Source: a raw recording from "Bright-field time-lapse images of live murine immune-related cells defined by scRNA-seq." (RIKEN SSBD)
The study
The depositors filmed single live mouse cells in bright field (Nikon Ti2-E, 20x objective), then isolated each with an automated cell picker and assigned its type by single-cell RNA sequencing. One set covers three cell lines (T cell, leukemia, hematopoietic progenitor); the other, which includes this movie, covers primary peripheral blood mononuclear cells (CD4+ T, CD8+ T and B cells).

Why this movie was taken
It is one of many recordings pairing a cell's label-free appearance over time with its sequenced type. This cell was typed as a primary CD8+ T cell. No treatment, stimulus or control is recorded; medium, temperature and substrate are unknown. The image is greyscale transmitted light in one focal plane; brightness is optical contrast and depends on focus, not a reporter. There are 30 frames, 1 min apart, from 0 to 29 min. The field is a 32 x 32 µm crop, enlarged 4x (bicubic) to 0.08 µm per pixel, with fixed contrast and no frames dropped or averaged. The crop appears to be re-centred on the cell in each frame (inferred), so travel across the dish cannot be read.

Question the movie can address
What do this cell's outline, size, internal texture and optical contrast look like over 29 min, and do they change?

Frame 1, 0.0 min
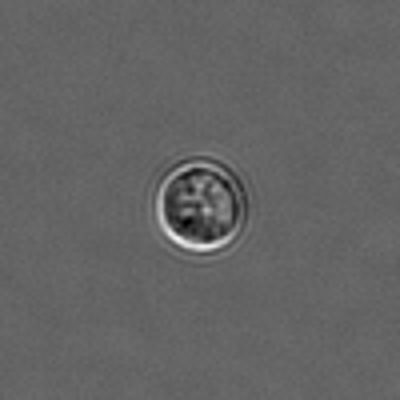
This CD8+ T cell starts the movie rounded and unpolarised, the shape expected of a resting lymphocyte with no strong adhesion or chemokine cue. Its outline is a nearly perfect circle about 6-7 µm across, typical of a small unstimulated mouse lymphocyte, and it shows no lamellipodium, uropod or bleb.

In such cells, a nucleus with much condensed chromatin fills most of the volume, leaving a thin rim of cytoplasm with a few mitochondria and vesicles. Beneath the membrane, actomyosin cortex linked by ERM proteins holds the sphere under tension. From other work, chemokine or antigen-receptor signals loosen that cortex locally, and actin polymerisation then drives protrusion, crawling or spreading within minutes.

The smooth, unbroken edge and sharp refractive step to the medium suggest an intact membrane with dense contents, though one frame cannot prove viability. The coarse interior mottling is probably chromatin clumps overlaid by organelles; unlabelled contrast cannot separate them, and focus affects it too.

The cell's type comes from its RNA, not its looks. Over 29 minutes, the recording asks whether this cell keeps its round shape, size and texture, polarises, or shows damage such as blebbing, swelling or loss of contrast. Crawling distance cannot be read, because the crop probably follows the cell.

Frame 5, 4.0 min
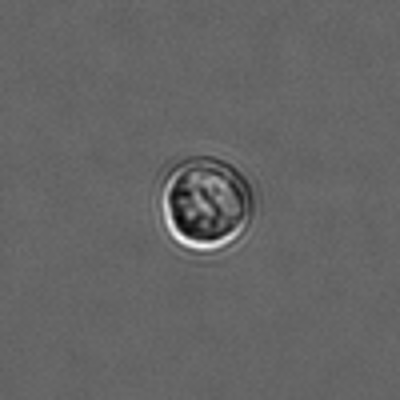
The CD8+ T cell stays round and unpolarised, but its interior is not static. Its diameter holds at about 6-7 µm and no protrusion or bleb appears, so the cortex still seems to be containing the cell under tension. The edge looks slightly flattened at 1-2 min and rounder again afterwards, too slight and brief to count as polarisation.

The internal pattern differs at every minute: by 4 min, elongated bands lie where separate spots were, and no single spot can be followed through. Chromatin clumps in a resting nucleus usually shift only a fraction of a micrometre over minutes, so chromatin rearrangement alone is an unlikely cause. Probably the weakly attached cell is rolling, or its nucleus is turning, bringing different chromatin and organelles into the focal plane; organelle movement could add to this. A small focus drift could also alter the pattern, and one-minute sampling cannot separate these possibilities.

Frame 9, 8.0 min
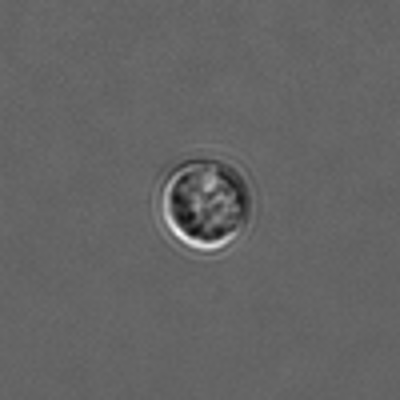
The CD8+ T cell stays a single smooth sphere, and nothing convincingly pushes out from its surface. At 7 min a pale crescent reaches about 2 µm beyond the bright rim, and by 8 min it is gone. In other cells a bleb can rise and retract that fast, once actomyosin reassembles under the detached membrane. But the crescent repeats the curve of the cell's own rim, and the grain of the empty medium quietens from the same side, as happens where two overlapping exposures are averaged; no bleb or lamellar veil would change the medium.

The crescent is therefore best read as a faint second exposure of the same cell, displaced by about 1.9 µm at 7 min and by less than 0.5 µm at 8 min. If so, the T cell shifted slightly between the two exposures, as a rounded, weakly attached lymphocyte can when it is carried or rolled, though imperfect alignment of the exposures could add to the offset.

The cell did not polarise: its diameter is unchanged and its edge is a smooth circle. The interior still reshuffles every minute, from bands to radiating streaks to finer mottling. The second exposure is too weak to explain that, so turning of the cell or nucleus still fits, with focus drift not excluded.

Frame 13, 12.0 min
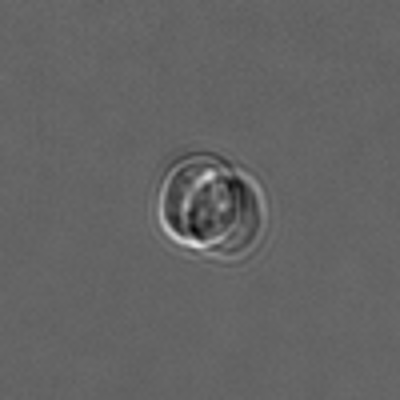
The CD8+ T cell now appears twice, because it is passing through a zone where two exposures are blended, and it keeps its round shape in both. From 9 min a crescent emerges along one flank, and by 12 min an inner arc completes a second outline. That outline is the same size as the first, about 6.5 µm, and the offset between them grows from about 1.4 µm to 2.2 µm.

A second cell or a bleb would add its own contrast and leave the first body unchanged. Instead the first outline weakens from nearly nine-tenths to about two-thirds of its earlier contrast while the second strengthens to about a third, and the grain of the empty medium quietens too. This is what a join between neighbouring image fields does when the cell moves between their exposures; linear blending of overlapping tiles is a standard step in assembling mosaics (PMC5504007). Division is also unlikely without prior growth or furrowing.

The outlines belong to one cell, so the offset partly reports how far it shifted between exposures, although imperfect alignment of the fields could contribute. With no leading edge in either outline, passive drift or rolling is the simplest cause. The interior pattern is a sum of two textures here and says little about chromatin.

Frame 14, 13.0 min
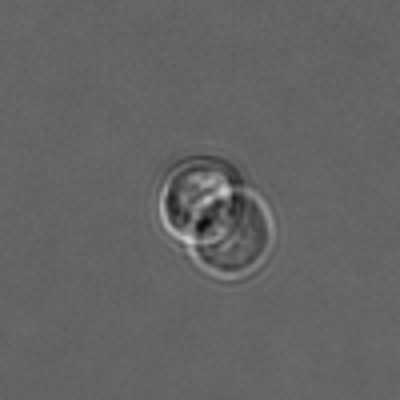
The two images of the CD8+ T cell lie further apart at this minute, about 3.6 µm against 2.2 µm at 12 min. The cell had probably moved by up to half its own width between the exposures, although alignment of the fields may vary as well. The fainter outline keeps nearly the same size, about 6.5-7 µm, and its near edge can be traced right across the other. Two averaged images give that; a bleb would be expected to grow from a neck.

The fainter image looks smoother because it supplies only about a third of the combined contrast. Its pallor is therefore no evidence of a fluid-filled balloon or of a cell with less condensed contents.

Neither image shows a leading edge or uropod. A T cell that crawls normally elongates behind an actin-rich front, so a displacement with an unchanged sphere points to passive drift or rolling. The time between the two exposures is not recorded, so the offset cannot be turned into a speed. The dark patches in the overlap come from superimposed textures.

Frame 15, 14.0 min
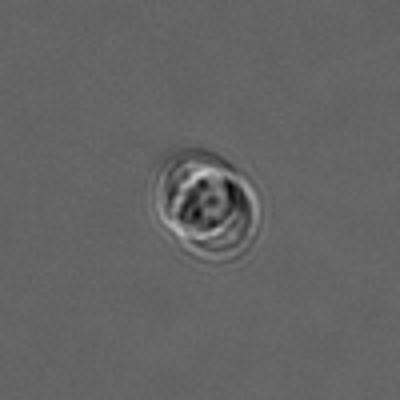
The CD8+ T cell shifted less between the paired exposures this time, so its two images lie only about 2.1 µm apart, against 3.6 µm at 13 min. Each frame pairs two fresh exposures of the cell, so the shorter offset does not mean that two bodies slid back together, and it gives no sign of cell-cell adhesion. It suggests that the cell moves unevenly, or that alignment of the fields varies.

Both outlines stay close to 6.5-7 µm wide and both rims are fairly sharp. Two cells stacked in the light path should lie at different focal heights, so this sharpness also favours one cell seen twice. The second image has grown to roughly two-fifths of the contrast as the first has faded to about half, which fits a cell still passing from one field into the next.

Neither image shows a leading edge, so movement by passive drift or rolling remains the simplest reading. The dark spots filling the overlap are probably superimposed chromatin and organelle textures, not new granules or condensing chromatin.

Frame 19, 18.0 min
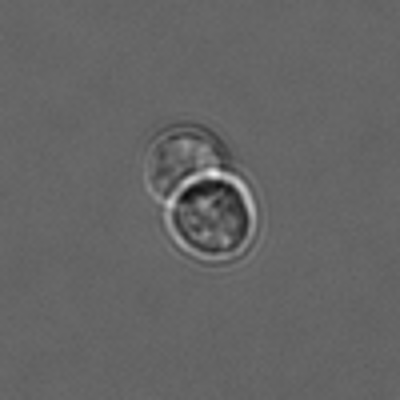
The CD8+ T cell passes the midpoint between the two image fields, still as one round, unpolarised body. Its two images are about 2.9 µm apart at 15 min, nearly coincide at 16 min, and separate to about 2.8 µm at 17 min and 4.3 µm at 18 min. At 16 min the cell had therefore hardly shifted between exposures, whereas by 18 min it had shifted by more than half its width. Such uneven steps fit a loosely held cell that is carried or rolled in fits and starts, though field alignment could add to them.

The image that was fainter at 13 min is now the stronger, with about three-fifths of the contrast. The pale, mottled body at 18 min is the formerly dominant image fading out, not a newly emerging cell or bleb. The stronger image always lies on the same side, in the direction in which the cell is passing between fields.

The rate of that handover, with the way it varies across the view, implies travel of roughly 5 µm/min along one axis if the fields hold still. A 6.6 µm sphere rolling at that rate without slipping would turn roughly 85° each minute, enough to bring a new part of the nucleus into focus every frame. Rolling is a guess, but it needs no leading edge, and none is seen.

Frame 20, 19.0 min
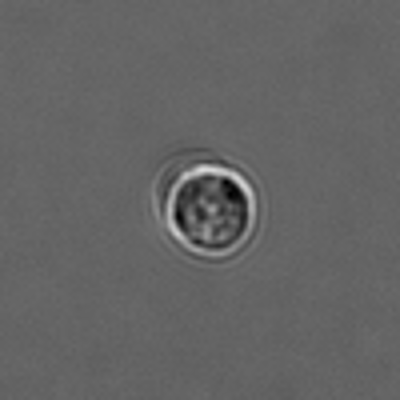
The CD8+ T cell is moving on into the new field, and its older image is fading. In one minute the offset between its two images falls from about 4.3 to 2.1 µm, so the cell shifted less between these exposures than at 18 min. The older image now shows only as a crescent carrying about a third of the contrast. Its remaining arc still follows the same circle, because it is fading rather than shrinking as a retracting bleb would.

The stronger image gives the better view of the cell. It is about 6.7 µm across, slightly rounder than at 18 min, with a complete rim and no protrusion. An unpolarised outline during steady displacement still favours passive drift or rolling over crawling.

The darkest patches sit just inside the rim, partly where the two images overlap, so superimposed textures can explain them without chromatin condensing.

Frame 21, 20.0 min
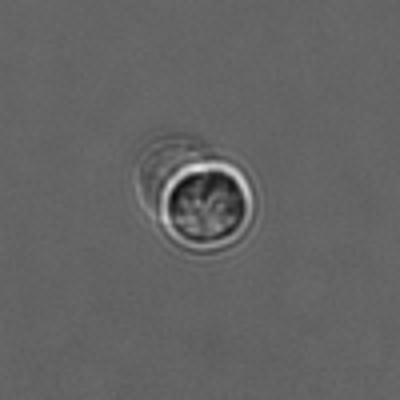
The CD8+ T cell keeps its round, unpolarised shape while its older image fades further. The two images lie about 3.4 µm apart, against 2.1 µm at 19 min, so the cell shifted more between this pair of exposures. The older image still lies on the trailing side, as expected for a cell that keeps drifting or rolling the same way.

The faint body is not a bleb, veil or neighbour. Its mottling is the T cell's own, diluted to about three-tenths of the combined contrast. Its flank looks fairly straight and its far edge is lost in the overlap because so little contrast remains, so this does not show flattening at a cell contact.

The T cell stays near 6.6 µm across. About seven-tenths of what is seen inside it now comes from one exposure, and its mottling still differs from the previous minute. Superposition alone is therefore not enough, and turning of the cell or nucleus, or a focus shift, probably contributes.

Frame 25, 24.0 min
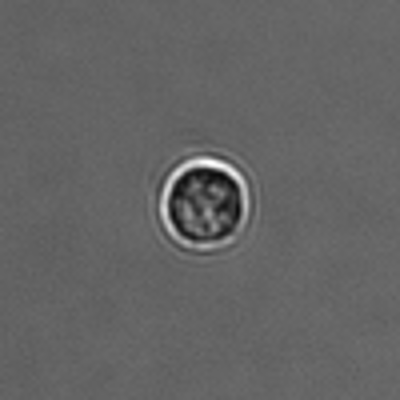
The CD8+ T cell completes its passage into the new field and is again seen as essentially one round outline. The older image dims from about a quarter of the contrast at 21 min to a faint fringe at 23 min and nothing clear by 24 min. Its offset stays near 3 µm through 21-23 min. A retracting bleb would shrink toward the cell and a departing neighbour would move away, but this image fades in place, as expected when one blended exposure loses its share. The grain of the medium recovers over the same minutes.

The T cell itself is unchanged by the passage: about 6.6 µm across, unpolarised and free of obvious damage. Its rim sharpens because a single exposure dominates, not because the cell becomes denser. The rim is now brightest on the side opposite to that at the start, probably because the light reaches the edges of the two fields from different angles.

The mottling still changes each minute with little superposition left, so this turnover belongs to the cell or to focus. Turning of the cell or nucleus remains the likeliest cause.

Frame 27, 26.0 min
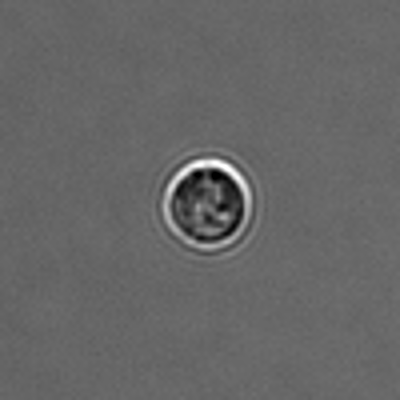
The CD8+ T cell stays a single round, unpolarised body about 6.6 µm across, now seen almost entirely in one exposure. Its edge shows a blunt corner and a flatter flank at 25 min, then is nearly circular again at 26 min. With no doubled image left to explain it, the corner probably belongs to the cell. It is too slight and brief to call a protrusion, so it may be a cortical fluctuation, or a slightly uneven cell seen from another side as it turns.

The cell's cortex evidently restores the sphere within a minute. In resting lymphocytes, ERM proteins held in their phosphorylated form tie membrane to cortex and keep the cell stiff and symmetric (PMC7073024), which would limit such bulges, though nothing here reports ERM.

The mottling still reshuffles each minute, ending with two dark patches beneath the rim. Overlapping images are therefore not needed to explain such changes; turning or focus drift probably suffices.

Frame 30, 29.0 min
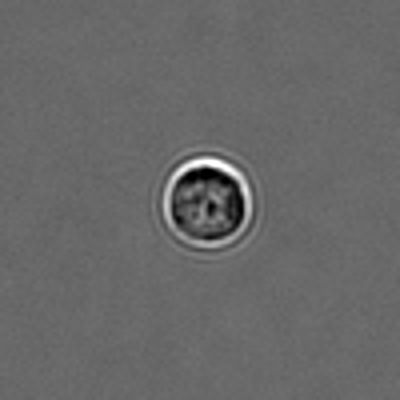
The CD8+ T cell ends the movie as it began: one rounded, unpolarised body about 6.6 µm from rim to rim, with an intact-looking edge and no sign of swelling, persistent blebbing or lost contrast. Its surface is not perfectly still. A blunt shoulder appears at 27 min, the outline is nearly circular at 28 min, and one flank is slightly flattened at 29 min. Because a similar corner appeared at 25 min, the cell may be slightly uneven and turning, or its actomyosin cortex may be fluctuating locally; neither amounts to a leading edge.

The interior pattern still changes every minute while the outline stays single, so turning or focus shifts remain the likeliest causes. Simple spinning in the plane of view does not bring one minute's pattern onto the next, so any turning probably rolls new material into focus.

The cell left the blended zone with the same size and basic shape it had on entering, as expected if one cell had been seen twice. Its rim and dark interior look stronger than at the start, but it is now seen in a different image field with differently angled light, so this does not show denser contents. Persistent size and roundness are consistent with a resting lymphocyte, though appearance alone cannot establish activation state.

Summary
This CD8+ T cell keeps the compact sphere of a resting lymphocyte. In such cells, a tensed actomyosin cortex encloses a large, chromatin-dense nucleus and little cytoplasm, and phosphorylated ERM proteins tie the membrane to that cortex and help keep the cell symmetric (PMC7073024). From 0 to 6 min it is a single round body about 6.5 µm from rim to rim, while its mottling changes every minute, probably because the cell or nucleus turns or focus drifts.

A faint crescent appears at 7 min, and from 9 to 23 min a second outline of the same size comes and goes up to about 4.3 µm from the first. This is almost certainly the same cell imaged twice where two overlapping image fields are blended. One outline fades as the other strengthens, and the grain of the empty medium quietens and recovers in step. The cell is best read as passing from one field to the next while drifting or rolling, with no second cell and no membrane balloon.

From 24 to 29 min the T cell is again single, about 6.6 µm across, with only slight corners or flattening. It never polarises or shows obvious damage.

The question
The movie answers this well. The cell is a nearly circular body of 6.4-6.7 µm from rim to rim with coarse mottling, and its size and basic shape do not measurably change. Its texture changes every minute, including when only one exposure is present. The rim and dark interior are stronger at 29 min than at 0 min, and the brighter side of the rim has switched. Both probably reflect different lighting in the two fields, so denser contents are not shown.

Between 9 and 23 min the outline and texture are sums of two exposures and should not be read as shape change. The frames cannot establish cell type or activation state. The crop hides the cell's path, but the handover between fields implies roughly 5 µm/min along one axis, if the fields hold still.

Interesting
1. A round cell seems to travel about 100 µm without a leading edge (moderate confidence in the travel, low in its cause). Another CD8+ T cell in this dataset, which crosses a similar join, is elongated with a trailing stalk, so crawling would probably have shown. Fluid drift, rolling or stage drift could move this one. Uncropped frames with fixed beads would separate stage from cell movement, and antibody block of integrins would test for adhesion.

2. The mottling reshuffles within a minute while the outline holds (moderate confidence that it is real, low in its cause). A 6.6 µm sphere rolling at 5 µm/min without slipping would turn roughly 85° each minute, and in-plane spinning does not account for the change; focus drift competes. Imaging every few seconds with DNA and membrane labels under focus lock would separate whole-cell rolling from nuclear rotation.

3. Slight corners or flattened flanks appear at 25, 27 and 29 min, when no doubled image can explain them. They could be cortical fluctuations or an uneven cell turning (low confidence). Labelled F-actin, with and without myosin inhibition, would test the cortical explanation.

